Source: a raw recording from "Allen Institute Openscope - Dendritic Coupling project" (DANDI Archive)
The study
Awake, head-fixed mice, free to run on a wheel, view Gabor-patch sequences or natural movies whose learned patterns are sometimes violated. A two-photon mesoscope records two depths at once, to ask whether coupling between apical dendrites and cell bodies depends on how well visual input matches predictions.

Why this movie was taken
It is one of many recordings in the collection, not chosen for what it shows. Female mouse 621602 (Rbp4-Cre;Camk2a-tTA;Ai93, 167 days), primary visual cortex, GCaMP6f in layer 5 pyramidal neurons (brighter when calcium rises with activity). Left: nominal depth 8 µm, aimed at apical dendrites; right: 343 µm, aimed at cell bodies. A bright cell may ghost at the same spot in the other panel. Gabor sequences run throughout (four 0.3 s images, then 0.3 s blank, every 1.5 s); violating sequences at 7.8–12.0 and 28.9–33.1 s. Mean running speed is 0 until about 34 s, then about 1 cm/s, returning to 0 at the end. The 42.55 s excerpt has 160 frames, about 0.27 s each, averaging three raw frames (11.2 Hz), so single images are barely resolved. Motion-corrected and denoised by the authors; fixed contrast set separately per panel, gamma 0.7. Scale not recorded; orientation uncertain.

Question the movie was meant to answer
Does activity in each plane, or the relation between planes, differ between regular and pattern-violating sequences?

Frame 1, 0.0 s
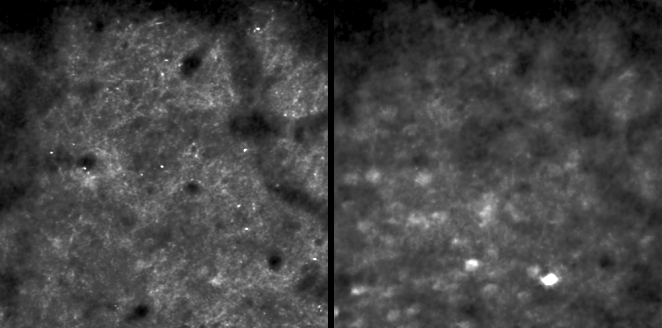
Layer 5 pyramidal neurons in primary visual cortex span the cortical depth. Their cell bodies and basal dendrites collect mainly local and feedforward visual input, while each apical trunk climbs to a tuft near the pia that receives largely feedback from higher areas. In other work, strong tuft input can trigger dendritic calcium spikes that promote burst firing, and back-propagating spikes can carry somatic activity up to the tuft. GCaMP6f reports the calcium entering during either event. The experiment asks whether this coupling shifts when a learned Gabor sequence is violated, as it would if feedback carries predictions.

Here the superficial plane shows a dense felt of fine processes, probably tufts of many overlapping neurons, interrupted by dark blood vessels, which exclude the indicator. The small bright puncta may be dendrite segments cut across, but could also be autofluorescent deposits. In the deep plane, one soma is very bright and another moderately so, among many dim cell bodies in hazy neuropil. The mouse is still and seeing regular sequences, so sparse somatic firing is plausible. A single frame cannot separate recent spiking from high resting calcium or strong indicator expression; only a later decline would show that these bright cells were active.

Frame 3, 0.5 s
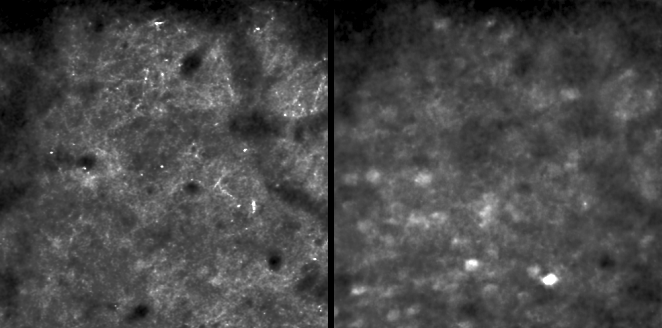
Calcium rises in several separate stretches of apical tuft, within about a quarter of a second after showing little change. A forked process in the middle of the superficial field, a short segment beside it and another near its far edge stand out from the felt, along with fainter thin branches. Their elongated, branching shapes fit dendrites of a few neurons. The diffuse felt itself brightens only slightly, and the deep neuropil does so in step, so many fine processes may be weakly active together, although an optical change shared by both planes could look alike. Back-propagating spikes or locally generated dendritic events could both light the branches, and this plane alone cannot distinguish them.

In the deep plane, a few dim, soma-sized patches also brighten, so some cell bodies may be active at the same time. At least two small deep spots match positions of newly bright dendrites, however, and are probably ghosts, not evidence of coupling. The moderately bright soma holds steady, consistent with sustained firing or high baseline fluorescence; the brightest one exceeds the display range, so a change in it would be hidden. With regular Gabors on and the mouse still, this activity needs no pattern violation or running.

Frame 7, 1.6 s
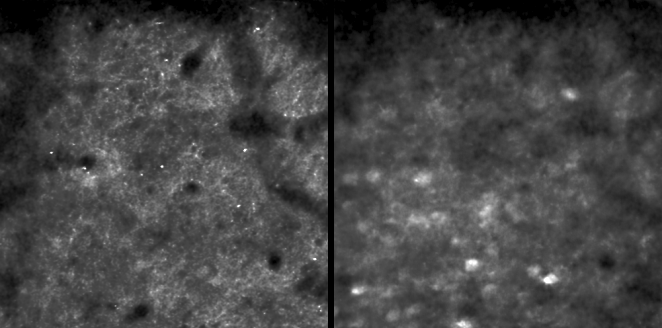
The tuft event ends within about a second: calcium in the forked process, its neighbour and the thin branches peaks near 0.8 s, mostly fades by 1.3 s and is nearly at baseline now. Rapid extrusion and buffering in thin dendrites would suit this, as would a brief burst. The small bright puncta persist, so they probably reflect steady fluorescence rather than this event.

At least two cell bodies, far apart, rise alongside the tufts and peak around 0.8 to 1.1 s. Both then dim, though one remains well above its starting level, as expected from slower clearance in a larger volume or from longer firing. A third soma, at the deep field's edge, brightens only as the tufts fall quiet. The planes overlap in time, then, but nothing yet links a given tuft to a given soma.

The brightest soma declines visibly, so part of its earlier signal was activity rather than just high baseline; the moderately bright soma some way from it stays steady.

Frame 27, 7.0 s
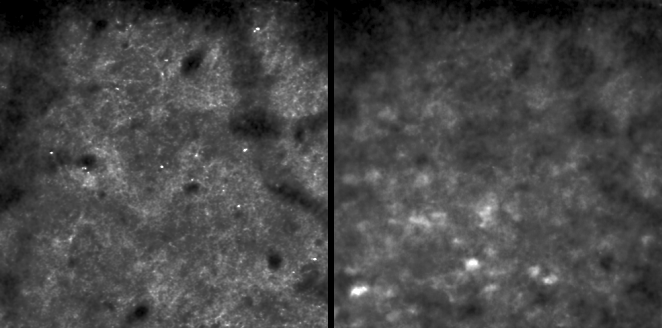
Layer 5 cell bodies fire in scattered, separate episodes while the tufts stay mostly quiet. The pair of somata that were bright as the tuft event ended, including the one at the deep field's edge, fade within one to two seconds. Another edge soma flares at 2.1 to 2.4 s, dims by 3.5 s and keeps only a faint residue, as a short burst followed by calcium clearance would. No comparable dendritic event accompanies it: its tuft may lie outside the superficial field, or its spikes may not raise tuft calcium detectably. In other V1 work, about 40% of layer 5 somatic events fail to reach the distal tuft [PMC6974354].

The initially brightest soma declines quickly until about 3 s, then holds a plateau that sinks only slightly. The moderately bright soma remains steady throughout, making strong expression or raised resting calcium more likely than bursting. Two other cells flare briefly, at about 4.0 and 5.9 s. By 7.0 s a soma that had dimmed earlier brightens anew, and one short tuft segment elsewhere brightens at the same moment. Both precede the violating sequences at 7.8 s, so they belong to the regular-sequence baseline.

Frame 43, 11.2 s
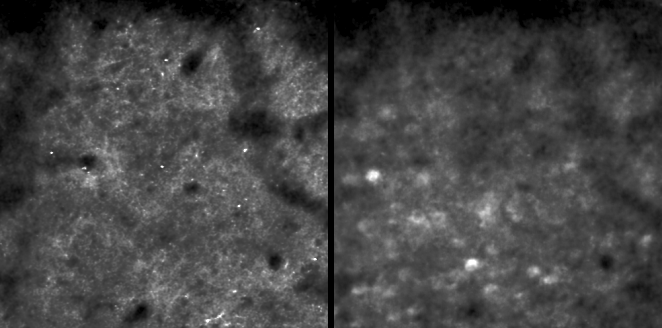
Layer 5 activity stays sparse as the violating sequences begin, with no field-wide surge in either plane. The soma that flared at 7.0 s loses most of its calcium by 7.8 s, so its burst belongs to the regular sequences. An edge soma starts rising at 7.5 s, before the first violation, and is nearly gone by 8.6 s.

The next clear firing comes only at 10.4 s, well into the violating block. The edge soma active near 2.1 s fires again and clears by 11.2 s. A second cell far from it, slightly raised since about 9 s, jumps within half a second, peaks at 10.7 s and is already declining at 11.2 s, which fits a short burst. In the same half second, several tiny tuft spots brighten and go dark, none directly above these somata. Then, from about 11.0 s, a forked dendrite with short companion segments at the superficial margin brightens, distinct at 11.2 s.

The tuft and somatic events overlap in time, but lie far apart laterally, and nothing shows that they belong to one neuron. All occur while the mouse is still, so running cannot explain them. Cells begin firing no more often here than in the preceding regular sequences, so a violation response is possible but not shown.

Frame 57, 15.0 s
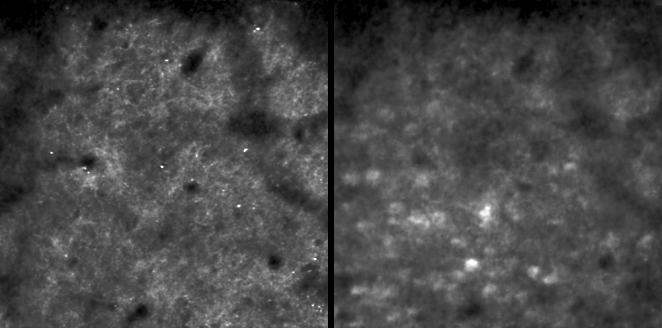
Layer 5 neurons return to brief firing as regular sequences resume at 12.0 s, with one tuft event and one soma lighting up together. The soma that peaked at 10.7 s loses much of its calcium by 12.6 s and settles on a modest plateau. The marginal forked dendrite fades sooner, by about 11.5 s, as thin dendrites usually do.

A different cell body jumps at 12.0 s, peaks at 12.3 s and is nearly back to baseline by 13.6 s. In the same frame a small branched tuft process at the superficial margin brightens strongly, then fades by 12.6 to 12.8 s. Both begin at the block boundary, so neither can be assigned to one condition. The shared onset makes them candidate compartments of one neuron, but they are laterally separated and a single coincidence proves nothing. Two weaker somatic flares follow near 12.8 and 13.1 s.

A central soma, set in hazy neuropil, then flares by 14.2 to 14.5 s and is fading by 15.0 s, clearly within regular sequences; such bursts need no violation. No comparable branching tuft event accompanies it. A few superficial puncta change slowly, without the abrupt onset of the dendritic events.

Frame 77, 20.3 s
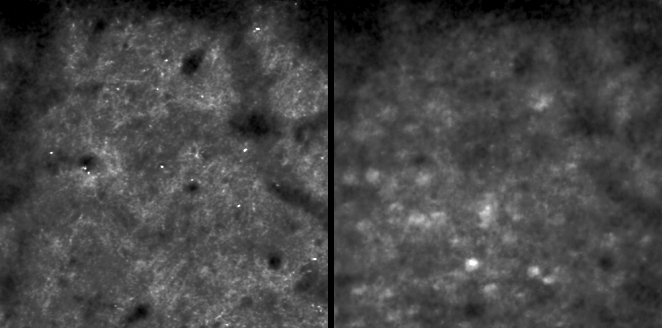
Layer 5 cells fire a few isolated bursts during these regular sequences, while the tufts stay quiet. The central soma that flared by 14.5 s loses much of its calcium by 16.9 s and keeps a hazy residue through 20.3 s. This slow tail could reflect gradual clearance, weak continued firing or raised fluorescence in the surrounding neuropil.

A soma on the far side of the persistently bright cell fires strongly at 16.1 to 16.3 s, clears within about a second and fires again, more weakly, at 17.9 s. The cell beside the initially brightest soma then jumps at 18.7 to 19.0 s and is almost back to its starting level by 19.8 s, a clear short burst. Far from it, a hazy patch appears between 20.1 and 20.3 s. It is broader than a compact soma, so it may be an out-of-focus cell or local neuropil; no matching superficial rise accompanies it, so leakage from the tuft plane is unlikely.

The tufts show no clear branch-wide event even as three deep bursts occur, as expected if some somatic firing does not reach the tuft or if these cells' tufts lie elsewhere. A few marginal puncta brighten over several seconds, too slowly for a burst; fine processes or slight depth movement could explain them.

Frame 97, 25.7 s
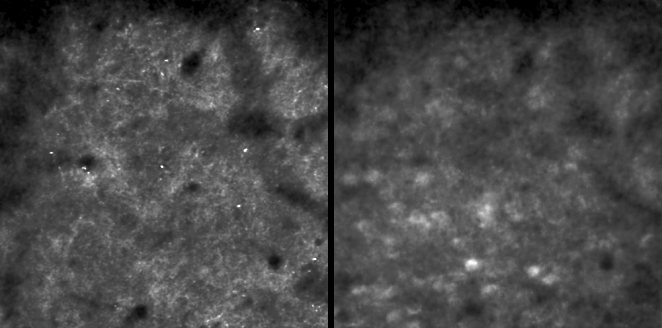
Layer 5 firing stays sparse and brief during these regular sequences. A soma between the hazy central cell and the persistently bright one is near baseline at 20.6 s, stands out sharply at 21.1 to 21.4 s, has lost most of its calcium by 22.2 s and is nearly gone by 23.0 s, probably a short burst. The distant hazy patch seen at 20.3 s also fades by 22.2 s, so it was transient rather than static haze.

At 23.0 s the forked tuft dendrite that brightened at 11.2 s lights up again, together with some of the same short companion segments; it peaks at 23.3 s and is fading by 23.5 to 23.8 s. The repeat makes one neuron's tuft, or a fixed shared input, more likely than chance co-activation of unrelated branches. The first event fell within violating sequences and this one within regular sequences, so violation is not required.

The cell beside the initially brightest soma brightens at about 23.5 to 24.1 s and two others flare, including one at the field's edge; all decline by 25.7 s. The dendrites lead these somata by about half a second, which argues against simple back-propagation from them, but no anatomical link is visible.

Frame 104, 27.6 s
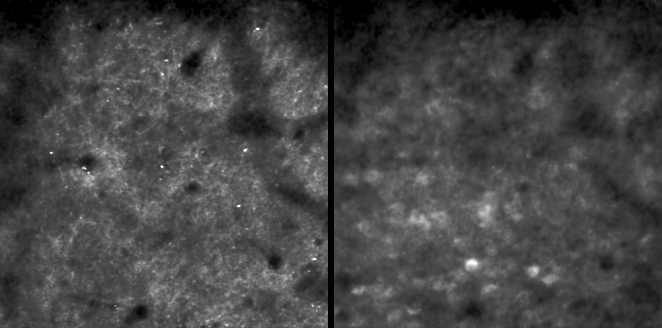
Layer 5 neurons are largely quiet over these two seconds. No cell body produces a clear new burst and no tuft branch lights up, which makes this a calm stretch just before the violations at 28.9 s.

Cells that were declining at 25.7 s give up only a little more signal, as residual calcium clearance would allow. The persistently bright soma barely changes, again fitting high resting fluorescence or strong expression, although steady firing is not excluded. The cell beside the initially brightest soma drifts back to its level before the last burst.

The deep neuropil dims slightly and gradually across a broad area, without any single cell standing out. Calcium in many small axons and dendrites may be falling together. However, dark vessel-like gaps become clearer in both planes, including a deep one matching a superficial vessel's position, so slight depth drift or changed shadowing by blood could do the same. This diffuse decline is therefore weak evidence for reduced network activity. The mouse remains still, so running plays no part.

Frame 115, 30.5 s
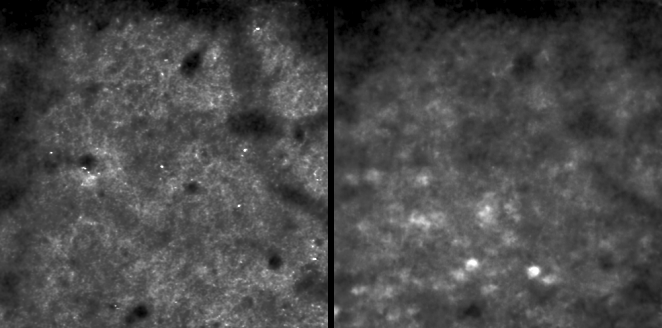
The cell beside the initially brightest soma fires in two separate episodes. Its calcium is steady until about 28.1 s, rises sharply by 28.6 s, falls much of the way back by 29.4–30.0 s, then jumps again by 30.5 s. Probably each rise is a short burst, with buffering and extrusion clearing the calcium between them. It had already flared near 19.0 and 24.1 s, so this is a repeatedly active neuron, distinct from the persistently bright soma, which stays level throughout.

The first rise precedes the violating sequences at 28.9 s, whereas the second falls within them. The same cell is therefore active under both conditions, and one repeat cannot show a violation response. By 30.5 s a dim cell beside the persistently bright soma also brightens modestly, a small patch appears at the deep field's edge, and diffuse fluorescence starts rising in both planes together. Several cells thus gain calcium within one quarter of a second, more like a small population event than isolated firing.

No tuft branch lights up with the first burst. With the second, small puncta become clearer at the superficial margin and fine processes beside a small vessel begin to brighten, possibly dendritic segments.

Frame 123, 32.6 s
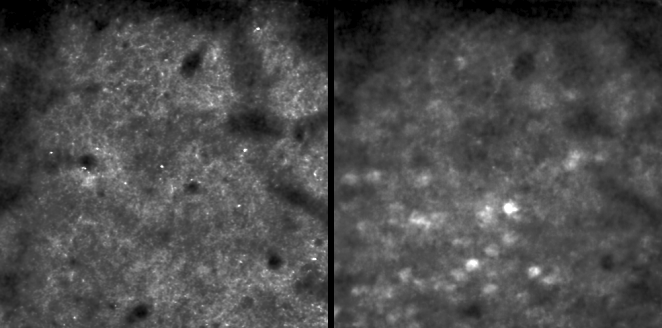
Several layer 5 cells fire almost together during these violating sequences, then others follow. Around 30.8–31.0 s the cell beside the initially brightest soma, a soma between it and the hazy central cell and one at the deep field's edge all peak, diffuse fluorescence rises in both planes, and fine tuft processes beside a small vessel flash. The flanking cell and edge cell mostly clear by 31.3 s and the third by 31.8 s. Between 32.4 and 32.6 s, a cell beside the hazy one flares abruptly, probably a burst, a more diffuse patch farther away brightens and the background rises again. Shared input or a change of brain state could recruit cells this way.

Short tuft segments on both sides of a large vessel light up by 31.3 s and are nearly dark by 31.8 s. A deep cell body roughly beneath them climbs as they fade and is brightest at 31.8 s, so simple ghosting fits poorly. This soma also peaked at 1.1 s, just after some of the same segments, making it a candidate partner. Dendritic initiation, slower somatic calcium or coincidence could explain the order; no connecting trunk is visible.

The recorded mean speed is zero, so running is not the cause, but similar baseline events preclude calling this a violation response.

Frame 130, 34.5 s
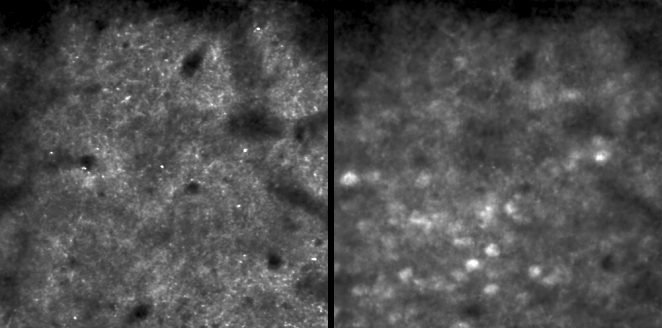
Layer 5 enters its most active stretch as the violating sequences end at 33.1 s and running begins near 34 s. Diffuse fluorescence climbs in both planes from about 32 s to its highest value at 34.5 s, while vessel interiors hardly brighten, so the rise probably comes from tissue: many weakly active processes at once, though blood-related optical changes could add. It starts before measured running, as a change of arousal would allow, and carries on after the violations stop.

Somata join at different times. Calcium in the cell beside the hazy one peaks around 32.9 s and is about half cleared by 34.0 s. A cell next to the persistently bright soma steps up at 33.2 s and stays high, suggesting repeated firing, and another flares at 33.7 s. The diffuse patch farther away fades by 33.7 s, while a cell near it climbs through 34.5 s. A soma at the opposite edge flares only at 34.5 s, so running could contribute there.

In the tufts, short segments light up briefly at different places at 32.9, 33.2 and 33.7 s. A compact 32.9 s spot sits exactly over the bursting soma and is probably leakage. The later segments have no matching deep flare, so their somata may lie elsewhere or the events may be local.

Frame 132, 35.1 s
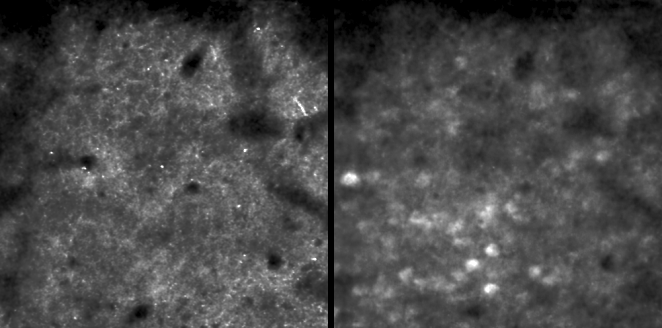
Layer 5 begins to quieten overall as the mouse starts to run slowly during regular sequences: diffuse fluorescence falls in both planes after its 34.5 s peak, even though single cells still fire. The cell that had been climbing since before running loses most of its calcium between 34.5 and 35.1 s, so its firing probably stopped just as locomotion began. At the opposite edge, the soma that flared at 34.5 s peaks at 34.8 s and is already declining at 35.1 s, consistent with a short burst. A cell body close to the persistently bright pair shows no sustained rise through 34.8 s, then starts to brighten at 35.1 s.

In that same 0.27 s step, a thin, elongated tuft dendrite lights up near a large superficial vessel. No matching deep soma lies beneath it, so leakage from a cell body is unlikely. The newly brightening soma lies far away laterally, so the coincidence does not establish coupling.

Cells change in opposite directions, which argues against a uniform running-related gain. Running could still contribute to individual rises, and the diffuse fall could reflect less activity or, as in GFP-control work, blood-vessel effects on fluorescence around locomotion [PMC12119086].

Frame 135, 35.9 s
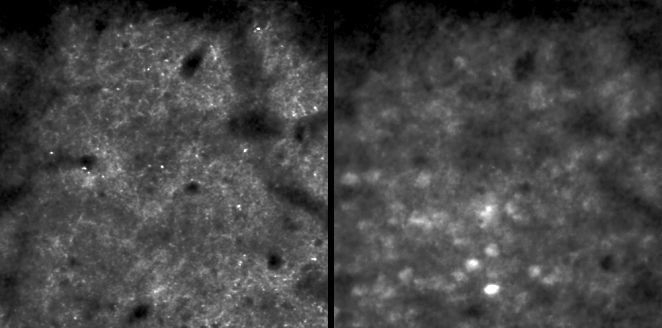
Layer 5 activity stays patchy during slow running, with one strong somatic event and a brief tuft event overlapping in time. In the cluster of three bright cell bodies, the one nearest the deep field's margin gains calcium sharply between 35.1 and 35.3 s and remains very bright through 35.9 s. A strong burst with slow clearance or continued spiking could produce this; the signal saturates the display, so its peak and early decay are hidden. Another cluster member loses signal while the third holds nearly steady. The opposite-edge soma mostly fades by 35.6 s despite continued running, further evidence against uniform locomotor gain. Meanwhile diffuse fluorescence in both planes drops back to about its level before the 32 s climb, so that surge was temporary and did not persist with locomotion.

The elongated tuft dendrite brightens further at 35.3 s, together with a second segment across a large vessel. Both have dimmed clearly by 35.9 s. Their shared timing suggests branches of one neuron or common input. They peak as the soma jumps, but their wide lateral separation from it leaves coupling unproven. A faint superficial spot over the bright soma is probably its leakage.

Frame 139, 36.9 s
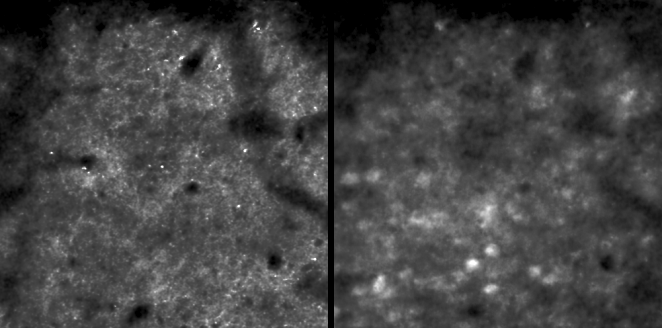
Layer 5 neurons hand activity from cell to cell during slow running, with members of the three-cell cluster firing and clearing on separate schedules. The soma nearest the margin stays very bright through 36.1 s, then loses much of its calcium by 36.4 s and keeps declining, which favours a burst followed by clearance over sustained spiking. As it falls, one cluster neighbour brightens abruptly at 36.4 s and is back to its earlier raised level by 36.9 s, while the third barely changes. One cell toward the field's edge rises steeply at 36.7–36.9 s, and a broader, distant patch brightens by 36.9 s, perhaps an out-of-focus cell or local neuropil.

In the tufts, short segments flanking a superficial vessel, along with marginal processes, peak at 36.7–36.9 s. A cell body at the deep margin on that side brightens over the same frames; it was also active beside the opening tuft event near 0.8 s. It is some distance from the segments and no trunk is visible, so back-propagation, shared input and coincidence all remain open. One tiny deep-margin spot matches a brightened superficial process and is probably leakage, not coupling.

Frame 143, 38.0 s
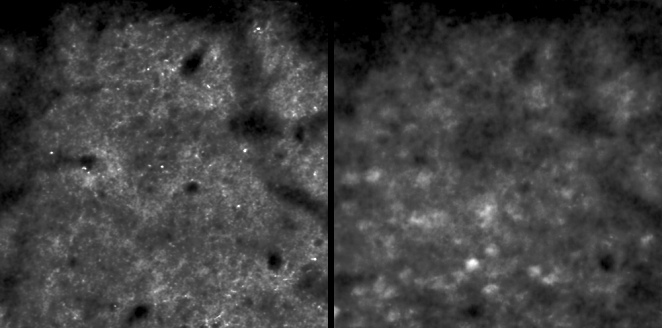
Most recently active layer 5 cells are clearing calcium, while a different neuron fires briefly and part of the tuft becomes active. The edge cell that had peaked at 36.9 s loses most of its signal by 37.5 s. The cluster member nearest the margin declines more gradually through 38.0 s, and its brightest companion holds nearly steady. The distant patch also fades, so it was a transient.

A soma well away from the cluster, which had also flared at 5.9 s, jumps at 37.2 s, stays raised at 37.5 s and is nearly gone by 37.7 s, probably a short burst. A cell cut by the field's edge, active earlier at 30.8 s, brightens at 37.5 s and is dimming by 38.0 s. Diffuse fluorescence in both planes sinks to its lowest level so far; vessel interiors darken too, so reduced activity cannot be its only cause.

As the tuft segments beside the vessel fade, several thin branches at another margin brighten from 37.2–37.5 s and remain visible at 38.0 s. They coincide with the forked dendrite seen at 11.2 and 23.3 s, which suggests one neuron's tuft or a recurring shared input. No matching deep flare lies beneath them, and the edge cell active at the same time is far away laterally, so coupling remains unproven.

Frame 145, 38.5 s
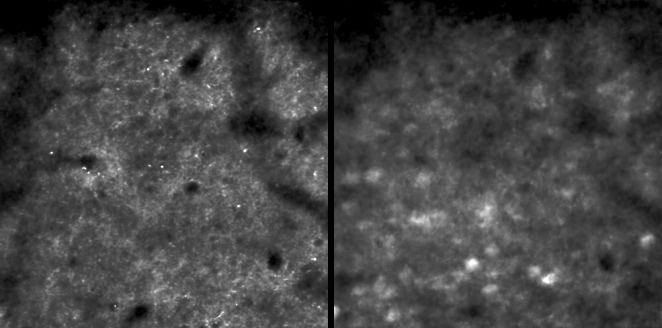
Two layer 5 cell bodies fire during slow running, while the tuft that was active earlier quietens. One is the soma that was brightest at the start of the recording. It sits at its low, settled level at 38.0 s, edges up at 38.3 s and jumps at 38.5 s, as a short burst would. This shows that its first decline was the clearing of an activity signal and that the cell can still fire. Its immediate partner and the persistently bright soma barely change, so the drive is not shared by all neighbours. A second cell, near the field's edge, brightens by 38.3 s and stays bright; it is the one that flared near 2.1 and 10.4 s. Neither has a matching bright superficial spot, so leakage is an unlikely source.

The thin marginal branches active since 37.2–37.5 s remain faintly visible. They lie laterally fairly close to the newly active soma, making it a better candidate partner than the distant edge cell considered earlier. However, the soma showed no comparable rise when these branches lit at 11.2 and 23.3 s, which counts against that pairing.

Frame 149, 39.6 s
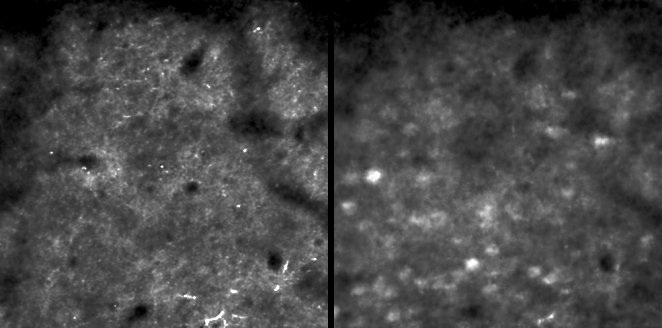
The tuft becomes strongly active in one abrupt step: between 39.3 and 39.6 s, a forked dendrite at the superficial margin and several neighbouring segments gain calcium together. They include the branches faintly active since 37.2–37.5 s and lit at 11.2 and 23.3 s, so the same dendrites are probably recruited again, now more strongly and across more segments. One neuron's tuft firing a dendritic calcium spike or receiving back-propagated spikes would fit; so would shared input to several tufts. In other V1 recordings, branches of one layer 5 tuft are usually active together and branch-specific events are rare [PMC6974354]. A forked deep signal matches the dendrite's position and shape, so it is almost certainly leakage.

The initially brightest soma dims after 38.8 s, well before this surge, which weakens its candidacy as the branches' partner. Two somata near another margin rise by 39.1 s, peak around 39.3 s and begin to dim, probably after bursts. A distant soma starts rising about 39.1–39.3 s, and one beside it jumps at 39.6 s with the tuft. That pair lies far away laterally, so the coincidence does not show coupling. All this occurs during regular sequences.

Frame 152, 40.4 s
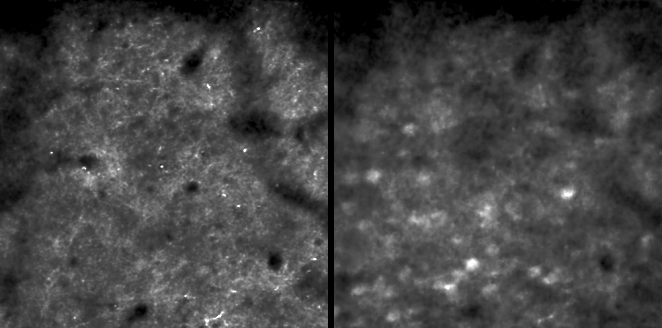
The tuft event now ends. Calcium in the forked dendrite and its neighbouring segments peaks at 39.9 s, is only a little lower at 40.1 s, then drops steeply by 40.4 s, leaving mainly a thinner fork. This is what an end to dendritic spiking or bursting would give, with thin processes clearing calcium within about a quarter to half a second. The forked deep signal fades in parallel, strengthening its reading as leakage.

Layer 5 somata keep firing in turn. The distant pair that had risen around the surge is nearly dark by 40.4 s, and the two marginal somata also lose calcium, one retaining a moderate level. Another soma flares by 39.9 s, peaks near 40.1 s and is largely down by 40.4 s, probably a short burst. As it falls, the cell that fired at 5.9 and 37.2 s jumps abruptly, and one near the persistently bright soma also brightens.

These new rises follow the tuft peak, but staggered timing and wide lateral separation make a common dendritic drive unproven. All occurs during regular sequences.

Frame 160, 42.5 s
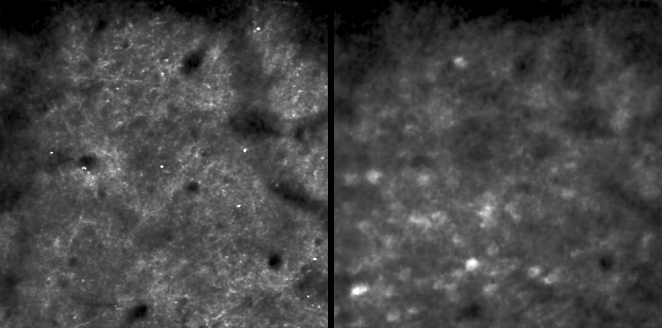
Layer 5 returns to sparse, sequential firing after the tuft surge. The forked dendrite falls back to about its pre-surge level by 41.2 s and then fades into the felt, so most of its calcium cleared within about a second of the peak. The two somata that rose at 40.4 s start dimming by 40.7 s and are largely down by 41.2 s, consistent with short bursts.

A short tuft segment beside a marginal vessel is brightest around 41.2–41.5 s, then fades. It lies at or beside the process that lit with a soma at 12.0 s, but that soma stays dark now, so the earlier coincidence gains no support. A distant soma stands out by 41.7 s and dims gradually, while the edge soma that fired near 1.1 and 7.0 s flares again at 42.5 s. A faint long process becomes clearer roughly above the first soma, but depth drift could also expose it.

Running is returning to zero, but these staggered changes show no common locomotor effect. Across the excerpt, both planes are active in regular and violating sequences; two violation blocks and untraced trunks cannot establish altered coupling.

